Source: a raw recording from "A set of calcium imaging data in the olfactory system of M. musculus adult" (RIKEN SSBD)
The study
In vivo two-photon GCaMP imaging of the adult mouse olfactory system, from sensory neurons to mitral/tufted cells, comparing activity during nasal airflow and during odors at several dilutions.

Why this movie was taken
It is one recording of many, not chosen for what it shows and possibly uneventful. The mouse is tracheotomized, with artificial sniffing at one cycle per 0.6 s (inferred). The olfactory bulb is imaged; the GCaMP3 signal is from mitral/tufted cells, probably dendrites in glomeruli (inferred). Odor: ethyl hexanoate 1:100 (inferred from the file label) for 12 s. Stimulus times are not recorded; onset near 55 s is inferred from other sampled trials in the series, so offset would be near 67 s. Both panels show the same 354 x 24 µm strip (0.66 µm per pixel). Top: fluorescence in gray. Bottom: dF/F against the mean of 48-53 s, blurred 4 µm: black no change, red +30%, yellow +80%, white +150% or more, blue -25%, cyan -50%. 291 frames, 0.096 s apart, each the mean of 3 scans, cover 48.0 to 75.9 s of an 81 s recording. No motion or bleaching correction; detector offset not subtracted.

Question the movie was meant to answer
Does the calcium signal change around the odor exposure or with the sniff cycle, and if so where, when and in which direction?

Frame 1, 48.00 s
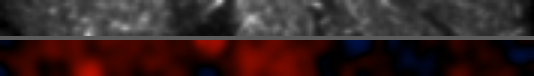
Mitral and tufted cells are the output neurons of the olfactory bulb. Each normally sends one apical dendrite into a single glomerulus, where its tuft receives glutamate from sensory axons expressing the same odorant receptor, while periglomerular and short-axon cells shape that input, largely by inhibition. The strip probably crosses several glomeruli: patches of finely mottled GCaMP3-labelled neuropil are separated by dark gaps that may be vessels or weakly labelled tissue, and one gap holds a bright oblique process. Calcium entering during spiking and synaptic drive raises GCaMP3 fluorescence, but the sensor's slow decay should smooth changes within a 0.6 s sniff.

The experiment asks whether ethyl hexanoate, expected near 55 s, recruits or suppresses particular glomeruli beyond the rhythm set by airflow, which can itself drive sensory neurons mechanically.

The bulb is now in its inferred pre-odor state, with artificial sniffing presumably running. Calcium signal in the left and middle patches sits modestly above its own 48–53 s mean, while the neuropil farther right is near or slightly below it. This regional difference could reflect sniff-locked activity, spontaneous firing or slow drift; one frame cannot separate them. Small hot spots, especially in the dark gap, may be noise over a dim baseline.

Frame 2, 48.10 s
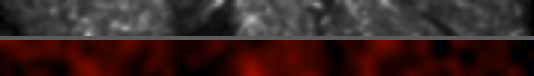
The mitral and tufted cells show no clear event yet; the tissue is still in its inferred pre-odor state, and the regional difference noted in the first frame has mostly gone. The neuropil right of centre, which was near or slightly below its own mean, is now modestly above it, while the left and middle patches stay mildly raised and the middle one has eased a little.

A small rise within 0.1 s is possible for GCaMP3 if many tufts receive synchronous input, for instance from one phase of the artificial sniff. Flicker or slight tissue movement would explain it equally well, and only a repeat at about 0.6 s would favour the sniff. The hot spot by the oblique process in the dark gap has disappeared within one frame, faster than GCaMP3 normally decays, which supports the earlier reading that it was noise or movement rather than dendritic calcium.

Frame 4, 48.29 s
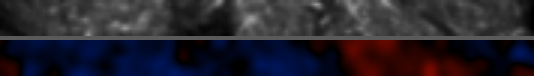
The mitral and tufted tufts in different parts of the strip are now moving out of step, which hints at separate glomerular units with different timing. The left and middle patches, mildly raised until 48.10 s, pass through their 48–53 s mean and are slightly below it by 48.29 s. The neuropil right of centre instead peaks near 48.19 s and is still raised, though already easing, while the far right edge has slipped below its mean.

In other recordings, mitral and tufted cells of different glomeruli prefer different sniff phases, so the right patch may simply lag the others by 0.1–0.2 s. The fairly sharp border beside the middle patch argues against a uniform brightness change. However, the fall is small, fast for GCaMP3 and extends weakly into the dark gap, so tissue movement could contribute. Recurrence of this order near 48.8 s would favour the sniff.

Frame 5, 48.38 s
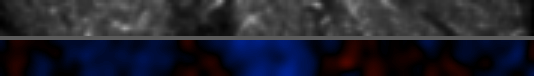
The tufts in the middle patch are moving into a calcium trough while their neighbours do something different, which strengthens the idea that this patch is one glomerular unit. Its signal has fallen further below its 48–53 s mean, across a block about 60 µm wide, plausible for a mouse glomerulus. The left patch stays only slightly low. The neuropil right of centre has lost most of its rise and is now a mix of small raised and lowered spots near its mean.

The middle patch's decline since 48.10 s would fit tufts between bursts of sniff-driven input, with calcium being cleared and GCaMP3 unbinding. Because the mean includes any active phases, this dip need not signify inhibition. The right patch still appears to lag, so it should reach its own low near 48.5 s if the sniff sets the timing. Focus shift remains possible, but it would have to affect neighbouring patches unequally.

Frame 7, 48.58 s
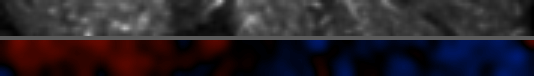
The tufts in the left patch have begun a new calcium rise while those at the far right are low, as expected if the artificial sniff drives regions at different phases. The left patch turns from slightly low to raised by 48.48 s and reaches about 7% above its mean by 48.58 s, roughly one 0.6 s cycle after it was raised at 48.00 s. Synchronous sensory input during one phase of airflow would probably do this, through synaptic drive and spiking.

The middle patch rises over the same 0.2 s, from about 9% low to its mean. It may trail the left, or may be pulsing at the same time on top of a lower, drifting level. The neuropil right of centre has only slipped just below its mean and shows no turn upward, so the predicted low near 48.5 s is met at the far right, about 6% low, but not there.

A uniform brightness change cannot produce these opposite directions. Still, the dim gap rises with the left patch, so out-of-focus fluorescence or tissue movement tied to breathing could contribute, and one apparent cycle does not prove a rhythm.

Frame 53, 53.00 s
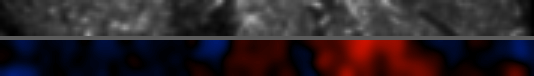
The mitral and tufted tufts in the middle patch now pulse at the sniff period before the inferred odor onset, so airflow alone probably drives them. Since 48.6 s the middle patch has risen and fallen about every 0.6 s, by nearly 20% from trough to crest, most recently from a trough near 52.5 s to a crest at 52.8–52.9 s. The left patch swings in step with it, but by only about 7%. The patch right of centre follows roughly 0.1 s later, less regularly, and averages 13% above its mean at 53.00 s, with spots near 25%. The far right has almost no regular rhythm.

The middle and right-of-centre patches are probably separate glomeruli whose sensory input or local inhibition differs in timing and strength; at 53.00 s a narrow band near or below its mean separates them. The middle patch's crests also grow over these seconds, so drive varies between sniffs.

Sideways tissue movement locked to the sniff is below 0.02 µm, too small to explain this. The dark gap pulses weakly in step, so out-of-focus light probably adds a few percent, and movement in depth remains possible. Later odor responses must exceed this swing.

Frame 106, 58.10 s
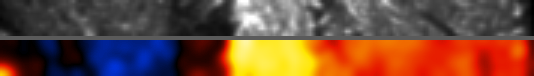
Ethyl hexanoate has excited tufts across the whole strip, and the glomeruli have since diverged into transient and sustained responders. The left patch fires first, rising at 54.83 s, followed by the middle patch about 0.1 s later, the far right about 0.2 s later and the right-of-centre tufts about 0.3 s later. Differences in receptor affinity or sensory latency would probably set this order. The left patch climbs to about 110% above baseline by 55.5 s; the middle and right-hand tufts peak near 55.8–55.9 s at about 140% and 105–125%.

The left patch then collapses. It halves by about 56.3 s and its part beside the gap falls below baseline by 57.1 s, ending 10–15% low, while its outer part returns only to baseline. Its neighbours stay excited at 58.10 s, the middle patch cycling between about 70% and 105% and the right-hand tufts between about 30% and 60%, so the odor is still arriving. Rapid adaptation of a sensitive receptor type, presynaptic inhibition, or inhibition from neighbouring glomeruli could each do this. In other mice, M/T glutamate responses often became strongly adapting at higher odor concentration, and suppressed calcium usually went with reduced glutamate input [PMC8059884].

The sniff rhythm continues on top: the middle patch crests near 57.62 s, about 0.1 s before the right.

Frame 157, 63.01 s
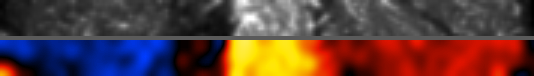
The tufts are still in the odor state about 8 s after onset, but sustained excitation has partly adapted while suppression has spread. The middle patch now cycles between roughly 40% and 78% above baseline, against 70–105% earlier, and the right-hand tufts between about 6% and 32%, nearly touching baseline in their troughs. Crests and troughs have sunk by similar amounts, so the sustained component is fading while the swing with each sniff hardly changes. Receptor adaptation in sensory neurons, or presynaptic inhibition of their terminals, would probably do this. After a longer odor exposure in other mice, reduced M/T responses were traced mainly to peripheral adaptation [PMC4585128].

The middle patch bottoms near 62.72 s and the right-hand tufts near 62.82–62.91 s, so the lag of about 0.1 s survives.

The left patch is now about 10–20% low across nearly its whole width, with only a few percent of sniff swing. Its earlier strong burst shows that this glomerulus does receive odor input, so lost drive is as plausible as lateral inhibition; focus drift or bleaching could add to it. A focus at its outer corner stays strongly raised and pulses with the sniff, cresting 0.1–0.2 s before the middle patch, perhaps the edge of another activated glomerulus.

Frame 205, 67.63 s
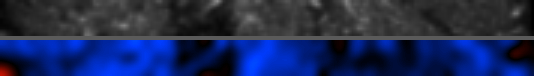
The tufts have lost their odor-driven excitation at about the inferred end of the ethyl hexanoate pulse. The middle patch gives its last strong crest, about 65% above baseline, near 66.6 s, is only slightly raised at 67.05 s, crosses baseline by about 67.2 s and is roughly 20% below it by 67.63 s. The right-hand tufts settle about 5–13% low.

The fall is quick at first and then flattens, as expected if sensory input has stopped and calcium clearance and GCaMP3 unbinding set the pace. No patch shows a clear rebound through the next full 0.6 s cycle, so airflow drive is also weak or absent. Receptor adaptation, presynaptic inhibition or lingering inhibition of the tufts could each explain that. Because the baseline includes sniff crests, losing them alone lowers the signal; bleaching may add to this.

The left patch had begun to pulse again late in the odor. Its swings grew to 10–14% and touched or passed baseline near 66.5 s, so odor input was still reaching it. At offset those pulses stop and the patch drops deeper, to about 12% low in its outer part and 19% beside the gap. This is the reverse of release from lateral inhibition, so lost or adapted drive explains its low signal better. Its outer corner remains raised, but less so.

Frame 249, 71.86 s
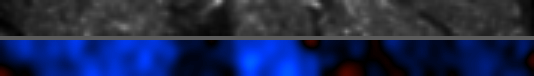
The tufts remain in a quiet post-odor state more than 4 s after the inferred offset, but not all to the same degree. The middle patch, which kept the strongest response to ethyl hexanoate, is still 20–25% below baseline and slightly lower than at 67.63 s. It pulses by only about 4% at the sniff period, little more than the dark gap does, so airflow drive to these tufts has not clearly returned.

GCaMP3 decay should be over by now, so the middle patch's deficit probably reflects lasting loss of drive: receptor adaptation, presynaptic inhibition of sensory terminals or local inhibition of the tufts. Uniform bleaching alone would not spare the right side, though focus drift could contribute.

The right-of-centre tufts fluctuate slowly. They rise to 5–8% above baseline near 68–68.5 s, sink to about 10% low by 71.1 s and climb back close to baseline by 71.86 s, which looks like irregular activity or slow drift rather than a restored sniff rhythm. The far right stays 5–12% low. The left patch is flat at 15–20% low, with no sniff pulses at all; its low signal has outlasted the odor, again pointing beyond inhibition tied to the pulse.

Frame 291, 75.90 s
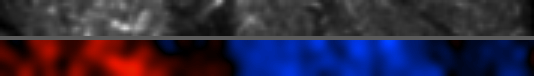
The left patch's tufts have moved from suppressed to active almost 9 s after the inferred odor offset, while their neighbours stay low. The rise starts near 72 s in a curved process, which passes baseline by about 72.5 s and stands roughly 30% above it by 75.4 s. The rest of the patch follows slowly, crosses baseline near 74.6 s and is mostly 5–20% above it at the end. Release from inhibition, recovery from adaptation, a delayed off-response or spontaneous firing could each drive this. Bleaching cannot explain a recovery. The process was already among the brightest structures of this patch before odor and dimmed during it, so it has regained calcium in place; a focus shift could still add to the change.

A weak sniff rhythm has probably returned. The middle patch crests about every 0.6 s from 72.15 s onward, lastly near 75.7 s at about 7% low after a trough 20% low. The left patch's outer part crests about 0.1 s earlier, as at 75.52 s. Before odor these two patches pulsed together, so this lead resembles the timing late in the odor rather than a simple return. The dark gap's own weak pulse means part of the rhythm may be out-of-focus light.

The right-of-centre tufts are about 10–17% low, so their rise at 71.86 s was not lasting recovery. The far right stays nearer baseline.

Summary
Mitral and tufted cell tufts receive sensory input in glomeruli, where local interneurons shape it; GCaMP3 reports the resulting calcium. Before odor, the middle patch pulsed at the 0.6 s sniff period by nearly 20% from trough to crest, with weaker pulses elsewhere. From 54.8 s every patch switched on: the left first, the middle about 0.1 s later, the far right about 0.2 s later and the right of centre about 0.3 s later. All peaked by 55.9 s, at roughly 105–140% above baseline. The left patch then collapsed to or below baseline by about 57–58 s while the others stayed excited. By 63 s the middle patch cycled at 40–78% and the right-hand tufts at 6–32%; the sustained part had faded, probably through receptor adaptation or presynaptic inhibition, but the sniff pulses persisted. Excitation collapsed near 67.1 s. The middle patch remained low through 75.9 s, whereas the left patch recovered from about 72 s and ended roughly 10–17% above baseline.

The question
The movie answers clearly for odor and largely for sniffing. Calcium rises in the middle and right-hand tufts from about 54.9 to 67.1 s, matching the inferred 12 s pulse. The left patch responds in two phases: a burst of about 110% lasting some 2 s, then 10–20% suppression. It falls further when the odor ends, which argues against odor-driven lateral inhibition as the only cause. Three other 1:100 trials of this strip repeat the onset order, the left burst and suppression, the post-odor deficit and the late left rise; in one, onset and offset both come about 0.4 s later. Sniff pulses exist before odor, mainly in the middle patch, are strong during it, with the middle leading the right by about 0.1 s, and are faint afterward. Sideways movement is too small to explain them, but the dark gap's weak pulse of about 3% each way persists throughout and is probably out-of-focus light or movement in depth. Unrecorded stimulus times, uncorrected focus and no odor-free trial limit the conclusion.

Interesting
1. The left patch responds first and strongly, then goes silent while its neighbours keep firing. A sensitive receptor type may adapt or be driven into presynaptic inhibition at this concentration; in other mice, glutamate input to these cells often became strongly adapting at higher concentration [PMC8059884]. Confidence: high in the pattern, low in the cause. Test: lower dilutions, and image sensory terminals in the same glomerulus.

2. Odor changes the timing of the sniff pulses. Left and middle patches pulse together before odor, but late in the odor the left leads by about 0.08 s, and its own phase moves about 0.1 s earlier; the other three trials show the same shift. Odor may reset glomerular phase beyond what airflow sets. Confidence: moderate, because the left pulses are small and nearby glomeruli could leak in. Test: record the airflow, and sample faster with odor-free trials.

3. The middle patch stays 20–25% low at 71.86 s, longer than GCaMP3 decay explains, while the left patch recovers along a curved process that was bright before odor. Repetition across trials favours a slow after-effect over chance firing. In other mice, peripheral adaptation after a 30 s odor lasted minutes [PMC4585128]. Confidence: moderate, because focus drift and bleaching are uncorrected. Test: odor-free trials, longer recordings, a calcium-insensitive reference dye, and GABA-B block.

